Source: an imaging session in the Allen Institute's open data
# When a mouse keeps still, the inputs to its cortical dendrites can fall into step

A cortical dendrite listens to many axons, and for much of this session those axons spoke almost independently. Twice, about two minutes after the mouse had stopped running, that changed. Inputs on every imaged branch began to swell and subside together about once a second, and they kept it up for many minutes. The screen went on flashing gratings and the dendrites went on receiving a large visual response, but that response now said much less about what was on the screen.

The same dendrites held a second, much rarer kind of togetherness. Three separate sites were often active within milliseconds of one another, as if a single axon had made all three contacts.

## The system and the experiment

Excitatory axons release glutamate onto dendrites in brief, unreliable packets. A fluorescent sensor on the dendrite turns each release into a local flash, so the signal reports what a neuron is being told, before the neuron has done anything with it.

Here a SLAP2 two-photon microscope followed 203 sites, about 200 times a second, on 13 stretches of dendrite in two simultaneously imaged fields. The animal was a seven-month-old male mouse, injected over the left visual cortex and free to run on a wheel. The records do not name the sensor, the cell type or the imaging depth, or say whether all branches belong to one neuron. The flashes were point-like and, in these apparently denoised traces, fell to half their height in about 28 ms, which suits a fast glutamate sensor of the iGluSnFR family (Nature Methods, 2025). I therefore treat the sites as excitatory inputs, probably onto one or a few pyramidal cells. Very close neighbours share some light, so there may be fewer than 203 distinct synapses.

For 59 minutes the mouse passively watched full-screen drifting gratings, each lasting about 0.35 s, one every 0.7 s. Three mixed blocks showed 15 directions and a blank in random order. Between them came two long runs of one repeated grating, first 0° and then 90°. Each run was occasionally broken by a 45° grating, the perpendicular grating or an omission, each on 2% of trials.

Signal sizes below are percentages of baseline fluorescence, and differences are percentage points. Times run from the command to show a grating; the screen probably lagged by about 40 ms. All measurements come from this one session.

## Slow waves and what they cost

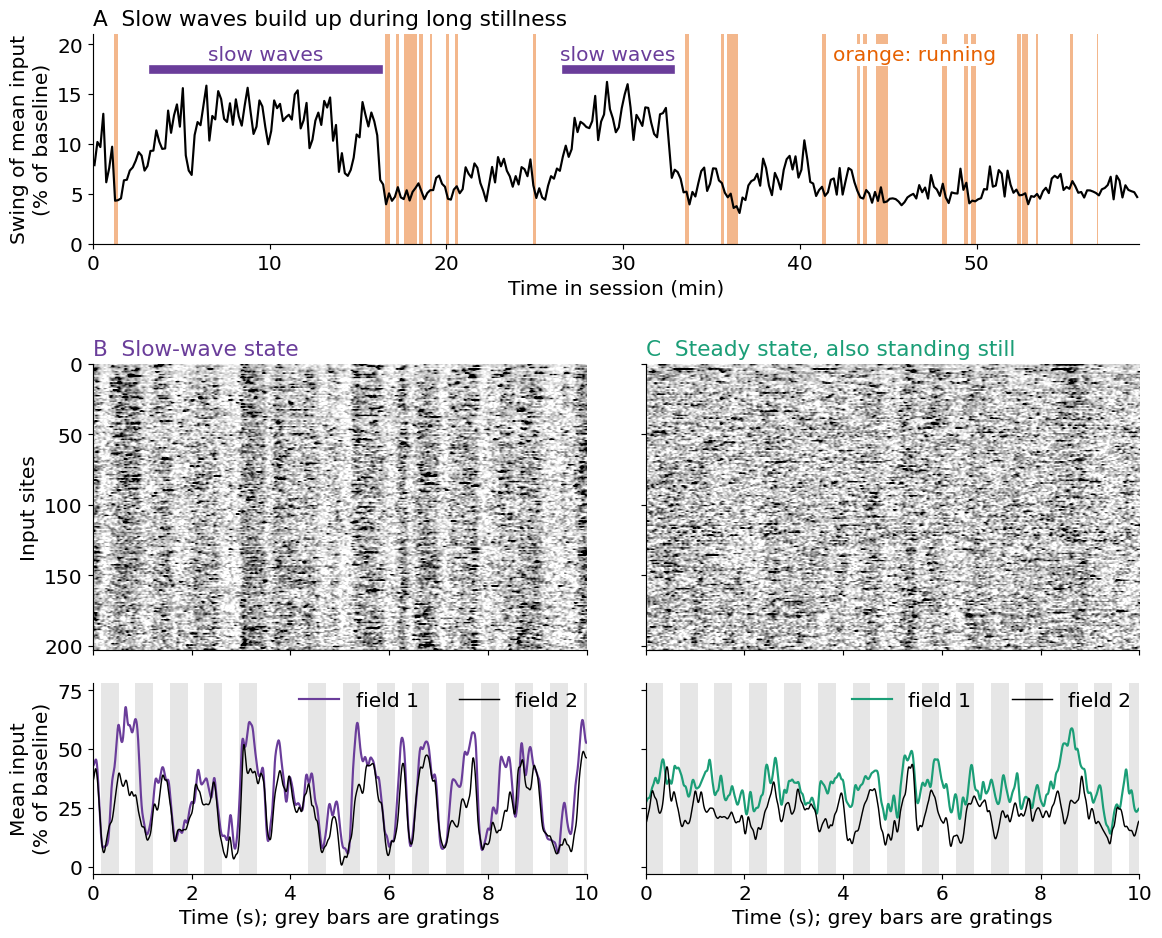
**1. During long stillness, independent inputs can gather into slow waves.** The mean input across sites fluctuated even after the average response to the gratings was set aside. This swing, measured as a standard deviation, was 5.0 points around running bouts, 6.6 after one to two minutes of stillness, and 12.0 after four to eight minutes. Its rank correlation with time since the last run was 0.78, against at most 0.20 when the two records were shifted in time.

I call periods with a swing above 10 points the slow-wave state, and still periods with a swing below 7 the steady state. They took up 29% and 41% of the hour. Running took 11%, and the rest was intermediate. Nearly all slow-wave time fell in two episodes lasting about 13 and 6 minutes, both within the first 33 minutes. They began 117 and 101 s after a run. Each ended as the mouse began to fidget on the wheel, 25 and 53 s before it ran again. Stillness was not sufficient, because two other pauses of more than four minutes produced no sustained waves.

The waves were irregular, with a broad peak of power near 0.9 cycles per second, distinct from the grating rhythm of 1.4. About 57 times a minute the whole input dropped into a lull, typically lasting 165 ms. The average correlation between separated sites was 0.15, compared with 0.036 in the steady state and 0.024 during running. All 203 sites followed the wave, and the mean signals of the two fields correlated at 0.86.

Mostly it was the timing of release that changed. Large release events occurred at about 0.3 per site per second in both states, though they were 15 to 30% more frequent in the second episode than in the steady periods around it. Within the waves they were four to five times more frequent on crests than in troughs. A single site became only 18% more variable, while the mean of all sites swung more than twice as widely. Weak correlations matter to a neuron because independent fluctuations cancel when summed and shared ones do not.

Tissue movement is a poor explanation. The waves were largest when the wheel was still, had the same sign at every site, and changed the rate of discrete events, although diffuse glutamate may add to their size. They also came, went and returned, which bleaching cannot do. They resemble the alternating active and silent states of drowsy or sleeping cortex, which arise in recurrent networks when arousal falls. Head-fixed mice often doze, increasingly so the longer they keep still, and can do so with open eyes (Turner and colleagues, eLife, 2020). Drowsiness is my best guess here, but no pupil, muscle or electrical recording was available to confirm it.

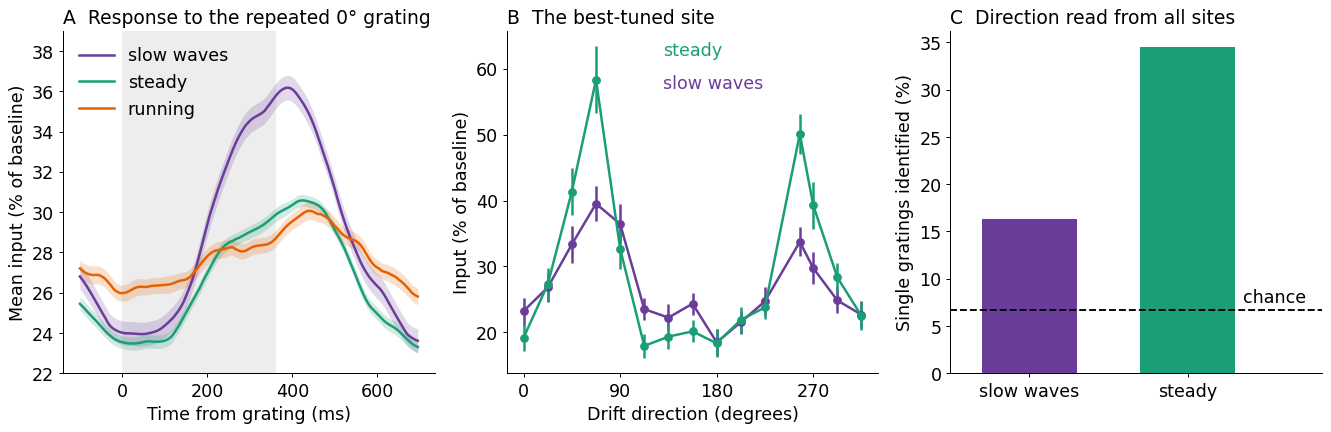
**2. During the waves, visual input stays large but loses detail.** Across the mixed blocks, 134 sites (66%) distinguished between grating directions, and 107 of these cared more about the orientation of the bars than about which way they moved. Single sites were poor witnesses. Direction explained 1.4% of the trial-to-trial variance at the typical tuned site and 19% at the best. Preferences covered all orientations, and only immediate neighbours, which may share light, were clearly alike.

Together the sites did better. In the steady state, their pattern identified which of 15 directions had been shown on 34% of held-out trials, where chance is 7%. With the same number of trials from the slow-wave state, the score was 16%. Accuracy was also lower during waves, by about a third, within each of the two mixed blocks that contained both states, so gradual drift cannot be the whole explanation.

The overall response did not shrink. In mixed blocks, mean input rose by 6.7 points per grating during waves and 7.3 in the steady state. For the repeated 0° grating the rise was actually larger during waves, 8.4 against 5.2.

Nor did the wave simply mask an intact message. With the shared fluctuation subtracted, accuracy did not recover. The tuning itself was a third shallower: differences between directions spanned 2.8 points instead of 4.2, as a standard deviation. A plausible mechanism is that in a drowsy network any grating can ignite a general burst, which recruits presynaptic cells regardless of their preference. Partly closed eyelids or a changed pupil could also blur the stimulus, and I cannot exclude that.

**3. Running flattens the rise and fall of input.** Running is known to enlarge visual responses in primary visual cortex, especially to large stimuli (Ayaz and colleagues, Current Biology, 2013). Here, from the steady state to running, the rise per grating fell from 5.2 to 2.3 points for the repeated 0° grating, and from 5.1 to 1.5 for the repeated 90° grating. It was smaller than in the surrounding still period in 17 of 19 running bouts. Mixed gratings were flattened too, but the 15 rare gratings met while running kept their size, 7.6 points against 7.8.

This need not mean weaker vision, because most of the change lay between gratings. With the 0° grating, the level reached during the stimulus was about 29% in both conditions, while the level just before it rose from 24% to 26%. The rebound on blank trials (finding 5) also vanished, falling from 3.5 to −1.3 points, although only 13 blanks came during running. Measured against a blank, gratings were no weaker.

Running thus seemed to fill in the dip that follows each grating, perhaps by easing inhibition. Counts of large events also suggest somewhat weaker drive during the grating, so the flattening is better established than its cause. Location may matter too, since running lowers activity in some higher visual areas (Christensen and Pillow, Nature Communications, 2022), and the exact area imaged here is unconfirmed.

## Rare and missing gratings

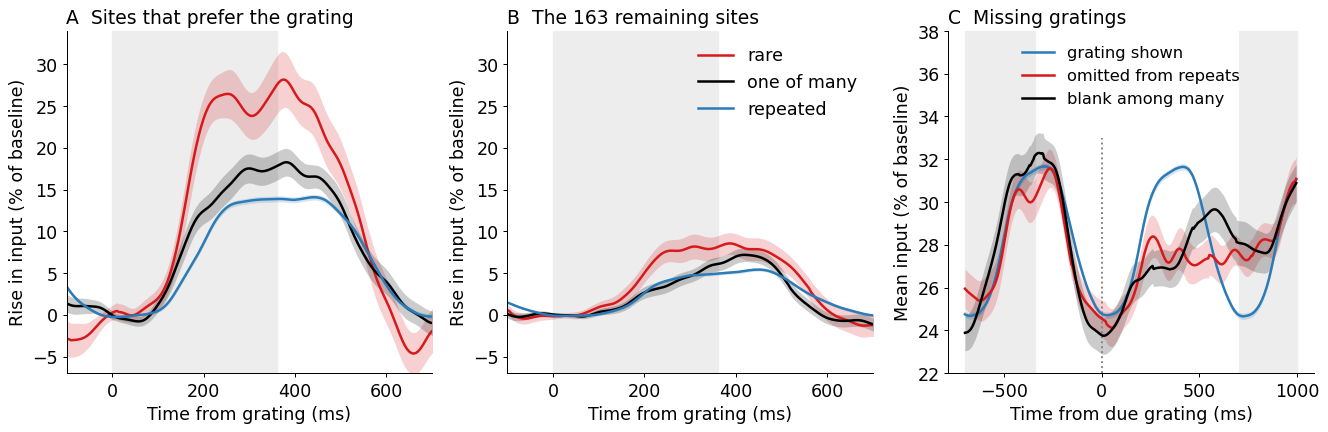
**4. A rare grating is already amplified when it reaches the dendrite.** The 0° and 90° gratings each appeared in three roles: endlessly repeated, one of many, and rare. For each I followed the 20 sites that favoured its orientation most, judged from their responses to other gratings. Outside the slow-wave state, these sites rose by 12.0 points when their grating was repeated, 14.9 when it was one of many, and 22.7 when it was rare. The last figure rests on 50 presentations and has a standard error of 2.1.

The ordering held for both gratings and within the steady state alone, and the mouse did not speed up after rare gratings. The excess appeared by 150 to 200 ms, on the rising edge of the response. The remaining 163 sites showed a smaller, uncertain version, with rises of 4.2, 4.6 and 6.9 points. Over a thousand repetitions therefore cost the preferring inputs only about a fifth of their response, whereas rarity added about half. The equally rare 45° grating, which lies closer to the repeated one, gave only an uncertain excess of about 3 points at the sites that preferred it.

An excess over the one-of-many condition is often read as a signal of surprise, and other work implicates feedback from frontal cortex in such signals (Hamm and colleagues, PNAS, 2021). Brief adaptation within the mixed blocks explains little of it here. Across all 15 directions, preferring sites rose by 15.8 points when a similar orientation had appeared within the last two trials and by 17.6 when none had, a difference within the noise. Rare gratings beat such rested ones by about 10 points in the level reached (p < 0.001), and by a borderline 5 points in the rise (p = 0.06).

Slower recovery remains possible, because a rare grating typically followed 18 s without anything similar, against 3 s for a rested one. Presynaptic cells or their terminals may regain strength over that time, or the circuit may boost what is unexpected. This session does not separate the two.

**5. The apparent response to an omission looks like recovery from a dip.** When an expected grating failed to appear, mean input rose by 3.1 ± 1.0 points, more than half the 5.4 produced by the repeated grating itself. This could pass for a circuit predicting the missing stimulus. Yet blanks in the mixed blocks produced the same rise, 3.5 ± 0.9, and no site distinguished the two. In both cases input climbed to a middling level and stayed near it until the next grating.

The likelier reading is that each grating leaves a trough behind it, about 3 points below the level reached on a blank screen, and the next grating arrives at the bottom of that trough. Lingering inhibition or synaptic depression could produce it. Roughly half of the ordinary visual response at this pace would therefore have happened with no stimulus at all. An expectation of timing alone remains possible, since all blocks shared the same rhythm.

## Individual axons and their timing

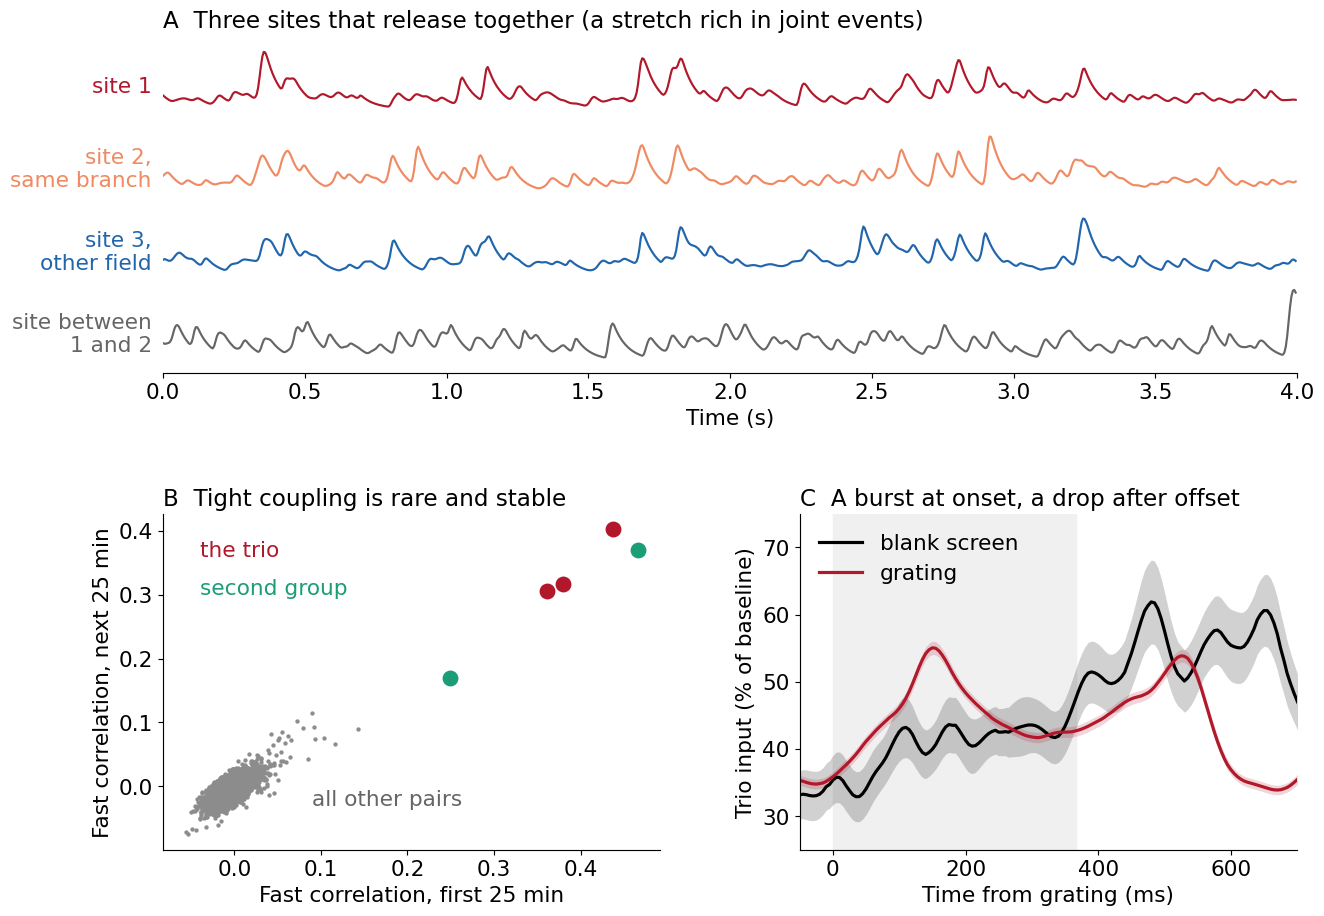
**6. A few separate sites behave like contacts of one axon.** On the timescale of single release events, and with the common fluctuation set aside, inputs were almost perfectly independent. Of 20,264 pairs of separated sites, 99% had correlations weaker than 0.04. Only five pairs exceeded 0.15, and they did so in both halves of the period examined.

Three of those pairs formed a trio, with correlations of 0.33 to 0.42. Two members sat on opposite sides of one dendrite, and the third lay in the other field. Their signals aligned to within 5 ms, the limit of the recording. When one had a large event, a given partner had one within 15 ms on 24 to 31% of occasions, against 2 to 3% one stimulus cycle later. Their direction tuning matched, with correlations of 0.77 to 0.91. They also shared an unusual time course, peaking about 150 ms after a grating appeared, climbing back towards their blank-screen level as it ended, and dropping sharply about 200 ms after it vanished.

Spreading light or glutamate is an unlikely cause, because a site lying between the two neighbours correlated with each at only 0.03. The members also often acted alone. Even when two had an event together, the third joined only 40 to 45% of the time. One axon with three terminals would behave this way, with each spike reaching all three and each terminal releasing by chance. These percentages are not release probabilities, because small events go undetected. If the branches belong to one cell, such repeated contacts would give it several chances to hear each spike.

The other two pairs amount to a second link between the fields, with a correlation reaching 0.42. That link could be one spot seen twice, although the two cross-field matches lie in positions that no simple overlap of the fields explains. Only anatomy could prove a shared axon, and tightly synchronised presynaptic cells remain an alternative.

**7. Inputs rise in a repeatable order, but the order depends on what drives them.** Among 152 clearly driven sites, the median site reached half its peak 210 ms after the grating command, and the middle 80% ranged from about 165 to 290 ms. These times include recovery from the preceding dip, so they are not pure transmission delays. For the 110 sites that rose to both repeated gratings, the order recurred across separate trials of one grating with a rank correlation of about 0.8. Between the 0° and 90° gratings it was only 0.25, and the typical site shifted by 50 ms.

The slow waves had an order too. Nine in ten sites fell between 24 ms ahead of the common wave and 24 ms behind it, and they kept their places from one half of the slow-wave time to the other (0.86). A site's place in the wave only weakly predicted its average visual delay (0.21). The two neighbouring members of the trio were early in both, leading the wave by about 30 and 40 ms. My guess is that timing mostly reflects how readily a given stimulus or wave recruits each presynaptic cell, more than a fixed route from the eye.

**8. A handful of inputs are turned down by every grating.** In mixed blocks outside the slow waves, 54 sites were reliably more active during gratings than during blanks, and six were reliably less active. Each of the six fell below its blank level for all 15 directions, and their large events became 35 to 78% rarer. They resemble the suppressed-by-contrast neurons known from the retina, thalamus and cortex, although their source here is unknown.

All six were also more active when a repeated grating was omitted than when it was shown. Taken alone they could pass for omission detectors, but they responded no differently to an ordinary blank. They rode the slow waves in the same direction as every other site, and during the waves their suppression by gratings disappeared in five and weakened in the sixth. Even inputs that normally opposed the crowd were drawn into it.

## What this adds up to

In the steady state, these dendrites received many weakly tuned, nearly independent inputs, with a few that probably shared an axon. The pattern across them carried the orientation of the grating and was stronger when that orientation was rare. During the slow waves the same sites delivered at least as many release events, bunched together and carrying much less detail. The size of the summed response was a poor guide to its content, and "not running" covered two very different conditions of the circuit. This rests on two slow-wave episodes in one mouse, and the recording does not show what the receiving neurons made of either kind of input.

